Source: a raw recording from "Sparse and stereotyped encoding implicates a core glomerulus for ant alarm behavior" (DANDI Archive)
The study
The authors image calcium in the antennal lobe, the brain's first smell centre, of living clonal raider ants (Ooceraea biroi) while giving alarm pheromones, general odorants or paraffin oil (control). They ask how alarm pheromones are represented across glomeruli and how alike this is between individuals.

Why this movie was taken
It is one of many trials across ants, odours and concentrations, not chosen for its content. A worker 97-104 days into adulthood (ObirOrco-QF2, 15xQUAS-GCaMP6s, ie1-DsRed) received 48% 6-methyl-5-hepten-2-one, an alarm pheromone, from 2.3 to 7.3 s. GCaMP6s in olfactory sensory neuron axons brightens as calcium rises. Right antennal lobe by two-photon; stated as up lateral, right anterior, but the picture may be rotated or mirrored. Left panel: fluorescence, dim planes brightened. Right panel: largest dF/F among planes against the first two volumes, black 0% or less, white +150%; falls are not shown. Maximum projection of 8 of 33 planes, 15 µm apart, 35-140 µm deep, so depths overlap. 40 volumes, about 1.2 s apart, 0 to 47.18 s; 0.385 µm per pixel. Sideways shifts were cancelled; depth drift and bleaching were not corrected, and movement can cause speckle, patches or bright edges at right. No glomeruli are labelled.

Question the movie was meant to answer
Does calcium in the antennal lobe change around the odour pulse, and if so where, when and for how long?

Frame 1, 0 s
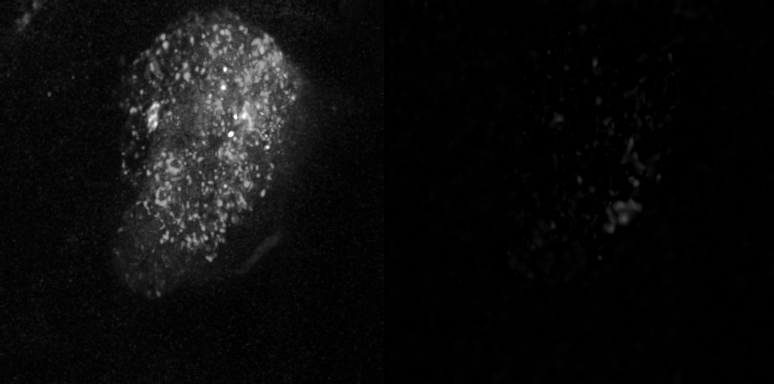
This is a worker ant's right antennal lobe, where olfactory sensory neurons from the antenna deliver their input to the brain. Their axons end in glomeruli, compact knots of synapses. In insects generally, neurons sharing an odorant receptor converge on the same glomerulus, so an odour is read as a combination of active glomeruli; clonal raider ants have about 500. Odour binding opens channels formed by a receptor and its partner Orco, spikes travel down the axon, and calcium entering the terminals triggers transmitter release. GCaMP6s is driven from Orco here, so it reports this sensory input rather than the interneurons or projection neurons downstream. The trial asks which terminals an alarm pheromone recruits, and for how long.

The lobe is now at rest, more than 2 s before odour. Resting GCaMP6s outlines it, with a dense speckle that is probably clustered axon terminals or accumulated indicator, and one end more weakly labelled, perhaps because fewer Orco-positive axons reach it. Most of the lobe sits near baseline. One faint cluster near the lobe's edge is slightly raised; since this volume is itself half the baseline, that means it was brighter here than in the next one, from spontaneous firing or slight movement, not from odour.

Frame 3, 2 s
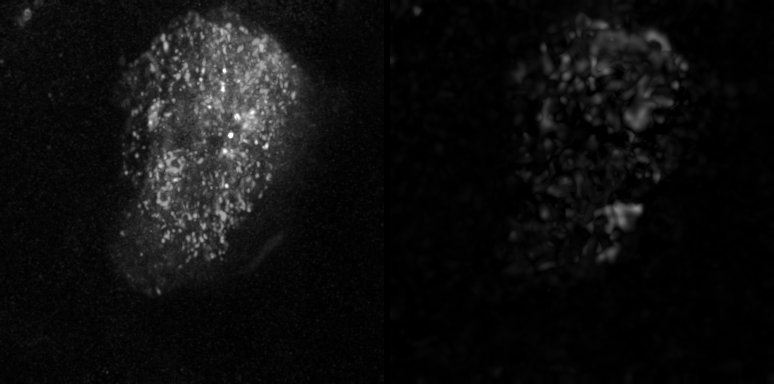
The lobe shows its first broad change just as the odour valve opens, but this is not yet a convincing odour response. Small dF/F rises appear across nearly the whole lobe, with broader patches in its more strongly labelled half. At the same time the resting speckle rearranges and a bright knot at the lobe's margin dims, which suggests the brain shifted in depth, bringing different terminals into the imaged planes. This is also the first volume not included in its own baseline, so some extra scatter is expected.

The cluster near the opposite edge, raised at 0 s and quiet a volume later, is up again and stronger. Because it already fluctuated before odour, its sensory axons may be firing spontaneously, or movement may be carrying it in and out of the planes. An early odour-evoked calcium rise is possible, but odour must reach the antenna and GCaMP6s takes time to brighten. A true response should persist in compact, glomerulus-sized regions over the next volumes.

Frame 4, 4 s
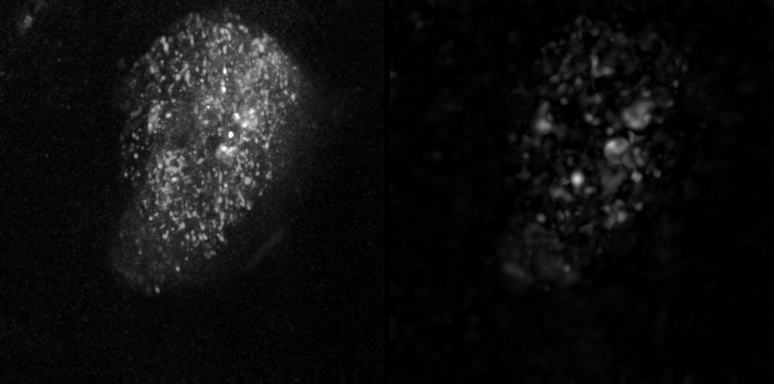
The broad rise has now resolved into a few compact regions in which sensory terminals probably hold more calcium, the first pattern resembling selective odour input. Early in the pulse, a rounded, glomerulus-sized patch appears in the middle of the lobe, and GCaMP6s fluorescence brightens at the same place. A neighbouring patch persists and becomes more compact; it was already raised by about a quarter at 2 s, which is early for an odour response. If both are real, sensory neurons carrying receptors sensitive to this ketone are probably firing, and calcium is accumulating in their terminals while most of the lobe stays near baseline.

The strongest rise is a much smaller spot, perhaps a few terminals or one bright speckle carried into the imaged planes. An elongated patch near the far margin rises as strongly as the neighbour, but it lies where a bright resting knot dimmed at 2 s, so displaced tissue is likely. The cluster near the edge that fluctuated before odour has weakened and broken up, which does not suggest a sustained odour response there. The weakly labelled end rises faintly and diffusely. Since the resting speckle is still rearranging, depth drift remains possible; persistence through the pulse would strengthen the case.

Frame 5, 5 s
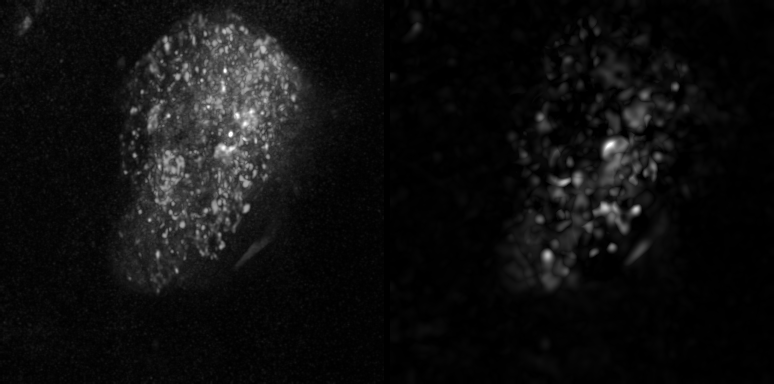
The middle of the lobe keeps its raised calcium for a second volume while odour is still flowing, as expected if sensory neurons tuned to this ketone keep firing and refilling their terminals with calcium. The rounded central patch stays in place and strengthens, mostly along one side. That crescent could mean uneven recruitment of axons within one glomerulus, or a displaced edge. Its neighbour is still raised but weaker, so it may receive less sustained input, or may be leaving the imaged planes.

Movement is clearly contributing too, and this is the largest shift so far. A slender structure outside the lobe, perhaps a trachea or nerve, shifts and sharpens, and an odour response in the glomeruli would not do that. The small spot that was strongest at 4 s is no longer there at that strength, favouring a displaced speckle over sustained firing. New spots appear toward the weakly labelled end, and the irregular cluster near the edge that was up at 0 and 2 s returns among them. Because that cluster came and went before odour, its return here is not evidence of odour input; the central patch remains the best candidate response.

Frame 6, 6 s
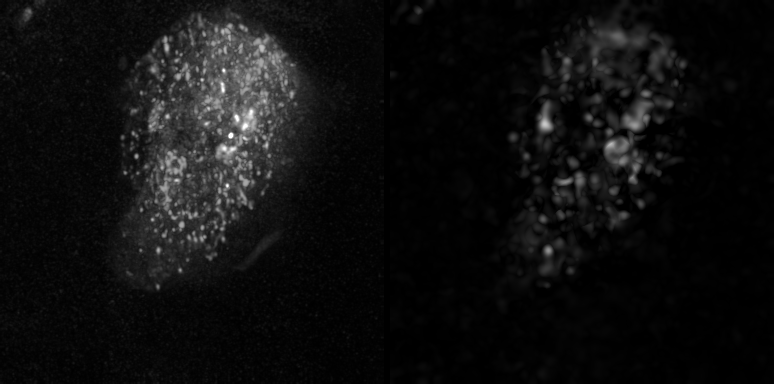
Sensory input now looks shared between at least two neighbouring glomerulus-sized regions, late in the odour pulse. The neighbour of the central patch strengthens, and GCaMP6s brightens there too, so the 5 s suggestion that it was receiving less input or leaving the planes now looks less likely. Calcium is probably building up in its terminals as firing continues.

The central patch stays in place, but its intense crescent softens and extends into a ring. In honeybees, stained sensory axons end mainly in a glomerulus's outer region [PMC4148592]; a similar arrangement here could give an active rim around a quieter core. A depth shift could also produce a ring, so the lower peak need not mean that firing is falling.

The elongated patch near the lobe's far margin, present since 4 s, becomes the strongest rise in the lobe. Yet GCaMP6s fluorescence there stays below its resting level, where a bright knot dimmed before, so displaced tissue explains it better than a later-recruited input. The irregular cluster toward the weakly labelled end has weakened again. A diffuse rise at the opposite end and the still-shifting slender structure show that drift remains a concern.

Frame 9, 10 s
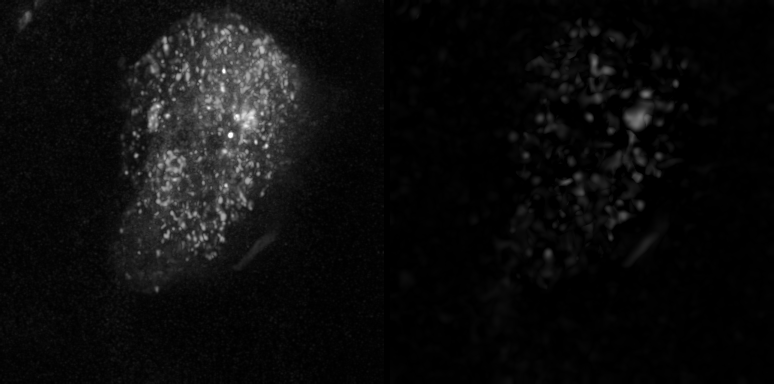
Calcium in one glomerulus-sized region outlasts the odour, while most of the other rises fade. The neighbour of the central patch strengthens as the pulse ends, fills out into a compact patch, and is still clearly raised, by about a third, more than 2 s after the valve closed. GCaMP6s stays bright at the same place. Its sensory axons probably responded to the ketone and are now clearing calcium; lingering odour, continued firing and GCaMP6s's slow decay could all prolong the signal.

The central patch behaves differently: it falls by about half as the pulse ends, returns faintly as a ring, then vanishes. Movement could produce this flicker. But at 10 s the surrounding terminals lie in much the same arrangement as at 4 s, when the patch was strong, so brief input that stopped or adapted is still plausible. The neighbour is the better candidate for a lasting response, and the central patch for a short one.

The elongated patch near the far margin and the diffuse rise at the strongly labelled end have also faded. The slender outside structure is still shifting, so drift is the simpler explanation for both.

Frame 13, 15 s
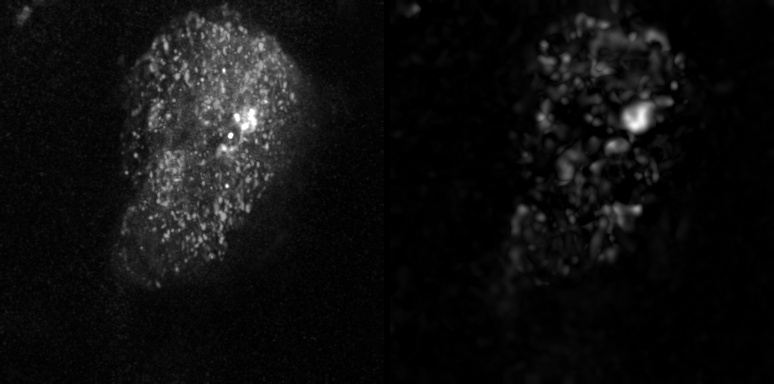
Calcium in the neighbour of the central patch does not simply decay after the odour: the signal strengthens, dips, then reaches its highest level of this interval more than 7 s after the valve closed. This weakens the 10 s idea that its terminals were only clearing calcium. GCaMP6s fluorescence brightens at the same place, so renewed or continuing sensory firing is possible, driven by lingering ketone or by spontaneous activity.

Depth movement could also explain much of the rebound. Both of the patch's high points coincide with a wider rise across the lobe, and the slender outside structure has faded from view at the latest one, as if the imaged planes now cut through a different, brighter part of the glomerulus.

The central patch reappears in this latest volume, in the same place and shape as during the pulse but weaker. Its terminals may be moving back into the imaged planes, or briefly firing again. The irregular cluster toward the weakly labelled end holds its shape over three volumes; it is the same cluster that rose at 0 and 2 s, so it is not delayed odour recruitment but recurring movement or spontaneous activity.

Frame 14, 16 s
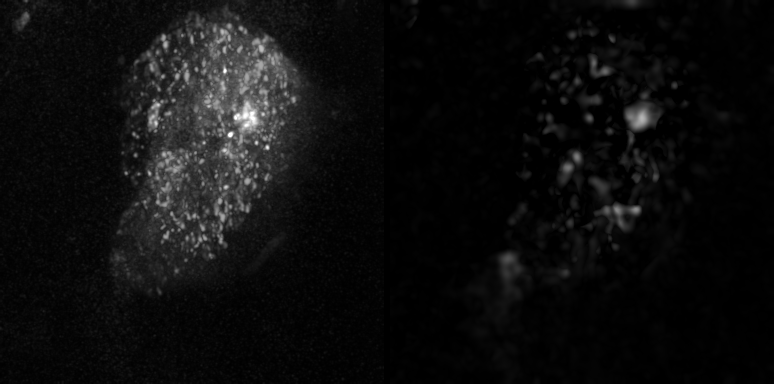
The terminals in the neighbour of the central patch keep raised calcium more than 8 s after the valve closed, though less than a volume ago. The broad rise across the lobe collapses and the slender outside structure reappears, so the brain has probably shifted back in depth. The 15 s peak was therefore probably inflated by movement. The patch nevertheless stays in place at glomerulus size, with bright GCaMP6s beneath it, which favours a real, lasting calcium rise. Lingering ketone or firing that outlasts the odour could sustain it; indicator decay alone seems less likely after the late rebound.

The central patch is gone again within one volume, in step with the shift, so its return at 15 s was probably movement rather than sustained input. The irregular cluster toward the weakly labelled end keeps its shape for a fourth volume, even through this apparent shift. It was already rising and falling before odour, so spontaneous activity or displaced tissue explains it better than recruitment by the ketone. A faint, diffuse rise at the weakly labelled end itself is not glomerulus-like.

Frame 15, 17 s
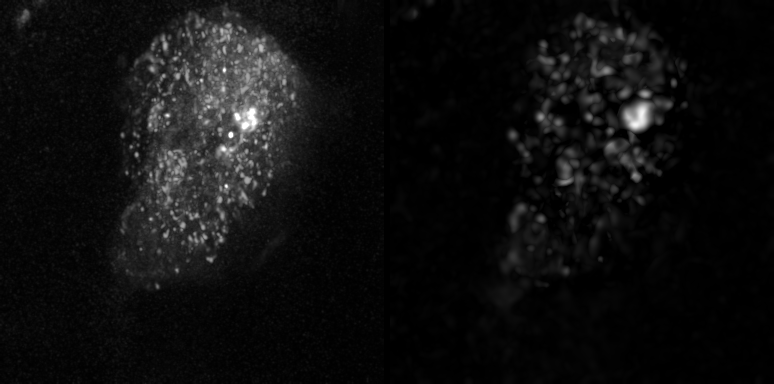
Calcium in the neighbour of the central patch is still raised about 10 s after the valve closed, but its renewed surge need not mean the sensory axons are firing harder. The patch returns to a strong, sharply rounded rise, and GCaMP6s brightens in compact spots beneath it. A wider, speckled rise returns across the lobe at the same moment, while the slender outside structure fades again. This is the third time the patch has peaked with such a shift, so brain depth probably sets much of its apparent strength. Its persistence at both apparent depths still favours lasting calcium, from lingering ketone or continued firing.

The irregular cluster toward the weakly labelled end disappears within one volume, as it did at 1 s and 8 s, which fits a structure moving in and out of the imaged planes. The central patch returns with the shift as a weaker crescent, just as it did at 15 s, so this is not new input.

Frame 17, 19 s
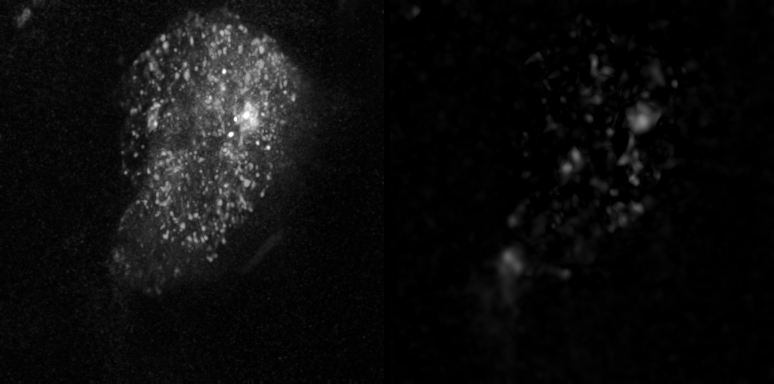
The sensory terminals in the neighbour of the central patch still hold raised calcium about 12 s after the valve closed, but the sudden fall in their signal is probably mostly movement. The patch stays strong for one more volume, then drops by more than half in the next while keeping its place and glomerulus size. GCaMP6s beneath it changes from separate bright spots to a more diffuse glow. The broad rise collapses across the lobe in that same volume and the slender outside structure reappears, so the brain has probably shifted back in depth. The terminals around the patch now lie close to their arrangement before odour, yet the patch is still raised by more than a third. This argues for real, lasting calcium beneath the movement-driven peaks. Some clearance may also be hidden in this drop, since GCaMP6s can dim within a second or so.

The central patch's crescent lasts through the strong volume and vanishes with the shift, supporting the view that it was not new input. A small rise at the weakly labelled end, with haze spilling beyond the lobe, returns as it did at 13 and 16 s, each time with the same shift, so it looks like displaced tissue rather than late recruitment.

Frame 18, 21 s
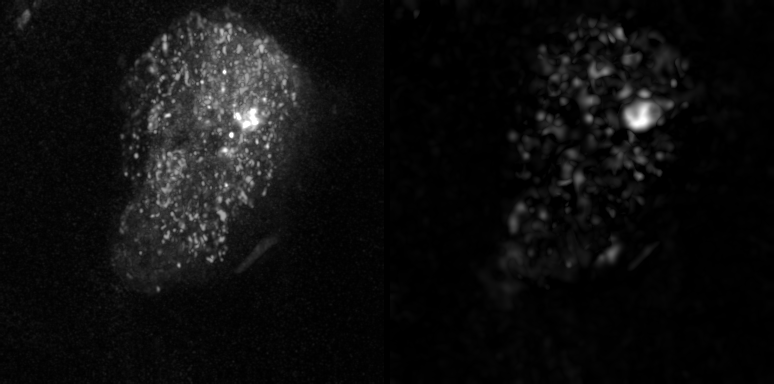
The terminals in the neighbour of the central patch again show very high apparent calcium, about 13 s after the valve closed, which firing that simply waned after 19 s would not give. The patch recovers within one volume at the same place, and GCaMP6s beneath it gathers again into compact bright spots. Speckle also rises across the lobe, so movement still contributes, but this peak differs from earlier ones: the slender outside structure sharpens instead of fading. My reading that the patch peaks at one particular brain depth was therefore too simple. Renewed firing driven by lingering ketone, added to tissue movement, is plausible, though neither can be measured separately here.

Within the patch, the rise is strongest along one side and weaker in a notch opposite, perhaps from unevenly active axon terminals or a displaced boundary. The small rise and haze at the weakly labelled end have largely gone, supporting displacement rather than late recruitment. No second glomerulus shows a comparably lasting response.

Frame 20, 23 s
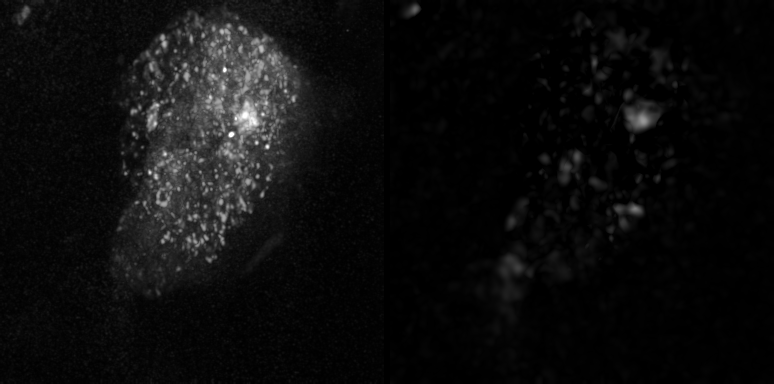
The sensory terminals in the neighbour of the central patch lose apparent signal again, and movement is enough to explain most of it. Between 21 and 22 s the patch falls from nearly 90% to about half above baseline while keeping its outline and notch. Some spots beside it hold their strength, so a pause in firing with calcium being pumped out is possible. But speckle in the patch's own half of the lobe falls by about as large a fraction, and the irregular cluster toward the weakly labelled end reappears in the same volume, as it has with earlier shifts. Whether the 21 s peak was renewed firing therefore stays open.

One volume later the speckle collapses across the lobe, the slender outside structure fades, and another structure outside the lobe brightens. The terminals around the patch again lie close to their arrangement before odour, yet the patch weakens only modestly further. Its sensory axons thus still seem to hold raised calcium almost 16 s after the valve closed. Haze also spills past the weakly labelled end, which fits displaced tissue better than odour input.

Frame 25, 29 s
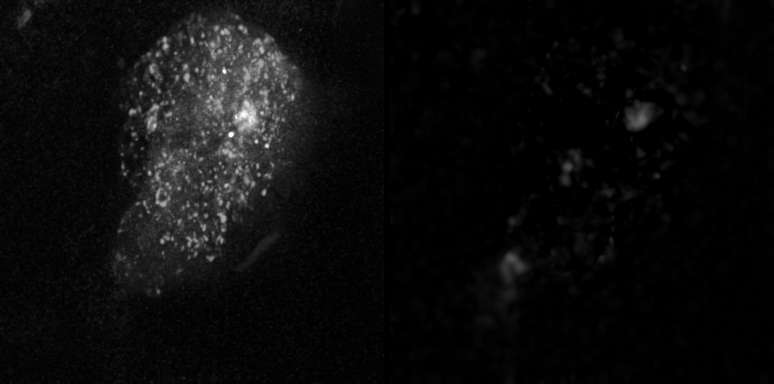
The sensory terminals in the neighbour of the central patch still hold raised calcium nearly 22 s after the valve closed, probably at a declining level beneath large fluctuations. The patch weakens slowly to 25 s, surges at 27 s, then falls over two volumes. At the surge, its angular outline becomes compact and round, GCaMP6s beneath it gathers into bright spots, and curved streaks appear toward the weakly labelled end. The angular outline returns a volume later, so a brief shift in depth explains the surge better than a burst of firing. This makes renewed firing at the similar 21 s peak less certain.

The final volume is more informative: speckle is low across the lobe, yet the patch persists at glomerulus size, favouring lasting calcium from lingering ketone or continued firing.

A fainter cluster in mid-lobe recurs with changing shape, and one at the weakly labelled end vanishes during the surge and returns. Neither is convincing as sustained input; the irregular cluster seen at 23 s is gone.

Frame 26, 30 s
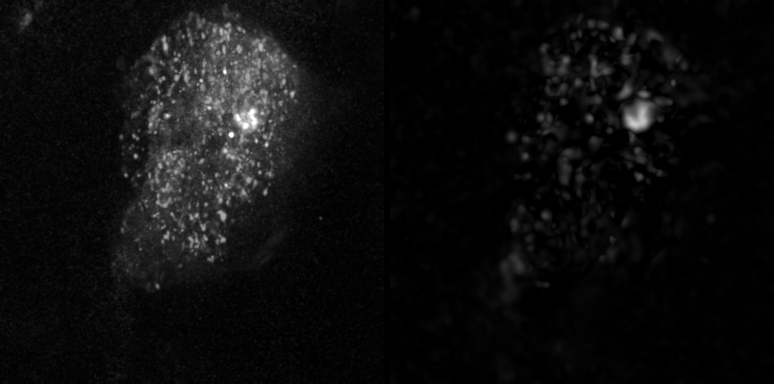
The sensory terminals in the neighbour of the central patch still appear to hold raised calcium about 23 s after the valve closed, but their sudden brightening is probably mostly movement. Within one volume the angular patch becomes round and much stronger, with a notch on one side, and GCaMP6s beneath it gathers into compact spots. Speckle rises and looks streaked across much of the lobe as the slender outside structure fades, which renewed firing in one glomerulus would not cause. The rounding repeats the 27 s surge, so the brain seems to move repeatedly between similar positions, perhaps through body or muscle movements. The weaker signal at 29 s is therefore probably the safer guide to lasting calcium, although some extra firing could be hidden here.

The mid-lobe cluster breaks into a different, curved shape, and the one at the weakly labelled end fades, so both still look like displaced tissue. No second glomerulus joins the response.

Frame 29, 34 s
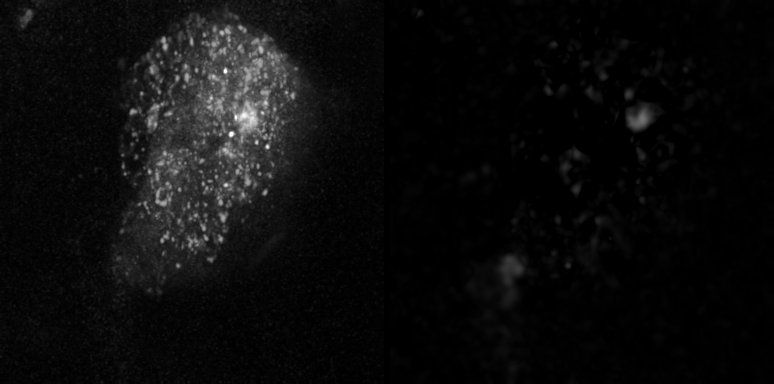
The sensory terminals in the neighbour of the central patch still appear to hold raised calcium nearly 27 s after the valve closed, but at a lower apparent level. The patch stays strong to 31 s, then falls by roughly half in one volume. GCaMP6s beneath it changes at that step from compact spots to a diffuse glow, as at 19 s, so movement probably accounts for much of the fall. Some calcium clearance may be hidden in it, since GCaMP6s can dim this quickly.

The last step is more informative: speckle fades further and the slender outside structure dims, yet the patch nearly holds its strength, with its position and notch unchanged. The terminals around it have returned close to their arrangement before odour, but the patch is still almost 30% above baseline. That favours lasting calcium, from lingering ketone or continued firing, over a steady displacement since baseline.

A faint mid-lobe cluster re-forms, and a rise at the weakly labelled end returns with haze spilling past the lobe. Both have come and gone before, so displaced tissue still explains them better than a second odour input.

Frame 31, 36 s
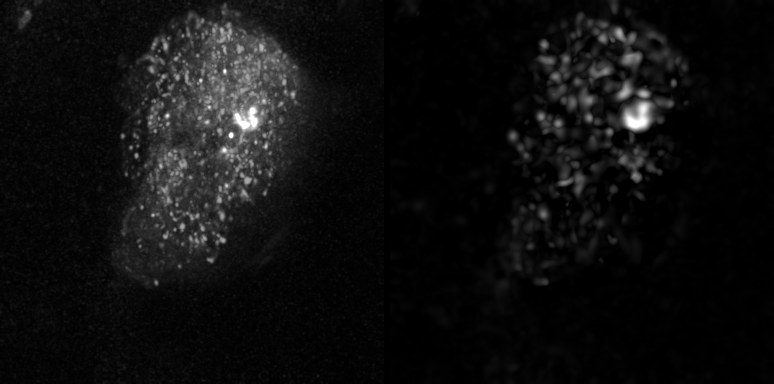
The sensory terminals in the neighbour of the central patch reach very high apparent calcium about 29 s after the valve closed, in a surge that movement at least partly explains. It builds in two steps. First the patch strengthens sharply and GCaMP6s beneath it gathers into compact spots, while speckle rises only modestly, mainly in the strongly labelled half. The slender outside structure sharpens too, so the brain is already moving, but some renewed firing remains plausible. Then speckle rises across the whole lobe and the slender structure fades as the patch peaks, so this second step is probably mostly movement.

The notch stays on the same side throughout, suggesting a real feature of this glomerulus, perhaps an area with fewer or less active axon terminals, rather than a displaced boundary.

A marginal cluster lasts one volume, the mid-lobe cluster breaks up and the haze at the weakly labelled end clears, so no second lasting input appears.

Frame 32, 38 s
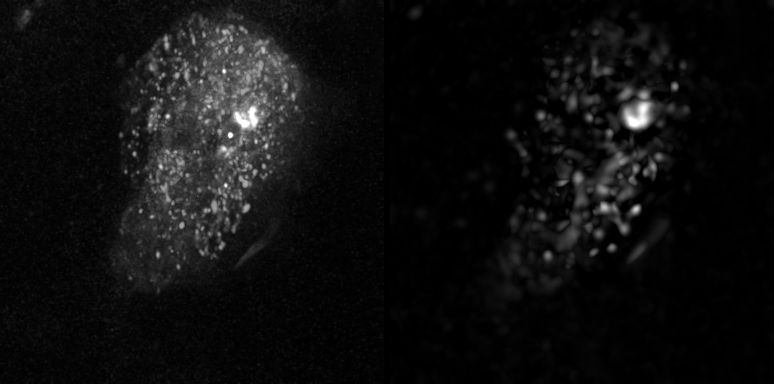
The sensory terminals in the neighbour of the central patch keep very high apparent calcium about 30 s after the valve closed, even though the brain moves again. Speckle falls across the strongly labelled half and rises as spots and elongated streaks toward the weakly labelled end, while the slender outside structure sharpens. This opposite change in the two halves looks more like a tilt or depth shift than new odour input. The lobe has in fact returned almost to its position at 5 s, with the same speckle, slender structure and irregular cluster. At 5 s the patch was about 30% above baseline; now it is more than 80%, with GCaMP6s clearly brighter beneath it. Movement is therefore a poor explanation for the whole growth, and lingering ketone or renewed firing could sustain it, though its brightest parts are near the display limit and could hide a change.

The central patch, strongest at 5 s, is weak in this matching position, which supports a short-lived input there during the pulse. The notch in its neighbour stays on the same side but narrows as the weaker flank fills in, so its width at least depends partly on depth or on which axons are active.

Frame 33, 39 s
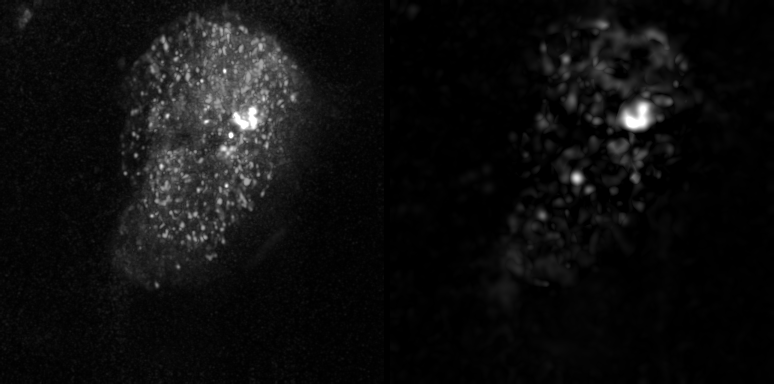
The sensory terminals in the neighbour of the central patch keep very high apparent calcium more than 31 s after the valve closed. Speckle and streaks fade through mid-lobe and toward the weakly labelled end, and the slender outside structure almost disappears, so the brain has shifted again. The patch still holds its place and, if anything, its intense core widens, with GCaMP6s remaining in bright spots beneath it. Speckle in the patch's own half does not fall, so movement may still add to its strength. But it has now stayed strong through two shifts in different directions, which favours continued or renewed firing, perhaps driven by lingering ketone.

The notch persists on the same side through this shift, supporting uneven axon recruitment or innervation within the glomerulus.

The irregular cluster toward the weakly labelled end vanishes, again fitting displaced tissue. A small round spot in mid-lobe stands at the same place as the strongest spot at 4 s, and the lobe now resembles its 4 s position, so this spot is probably a bright speckle moving back into the planes. At 4 s the patch was less than half as strong. Diffuse, ring-like rises in the strongly labelled half also repeat earlier ones, as at 2 and 15 s, and are not new odour input.

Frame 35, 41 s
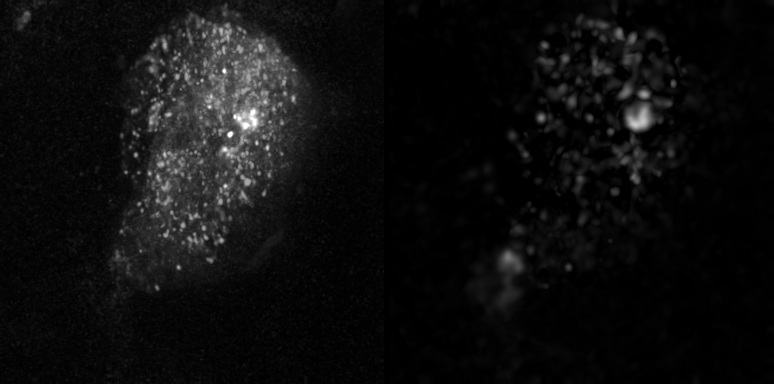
The sensory terminals in the neighbour of the central patch still hold raised calcium about 34 s after the valve closed, but their signal has just dropped, and movement probably explains most of the drop. The patch first holds its strength and notch for a volume while speckle rises across the lobe, so its signal does not simply follow the general movement. It then dims by more than a third in one volume, keeping its place and size, as GCaMP6s beneath it changes from bright spots to a more diffuse glow. Speckle across the same half of the lobe falls by about the same fraction, and a cluster and haze reappear at the weakly labelled end, spilling past the lobe, so the brain has tilted or shifted in depth. Some reduced firing and calcium clearance could be hidden within this.

The mid-lobe spot fades over two volumes and the ring-like rises weaken, so neither was lasting odour input. A small spot bordering the patch stands out more as its surroundings dim, but it has been raised through most of the interval since 36 s and barely changes, so it is probably displaced tissue.

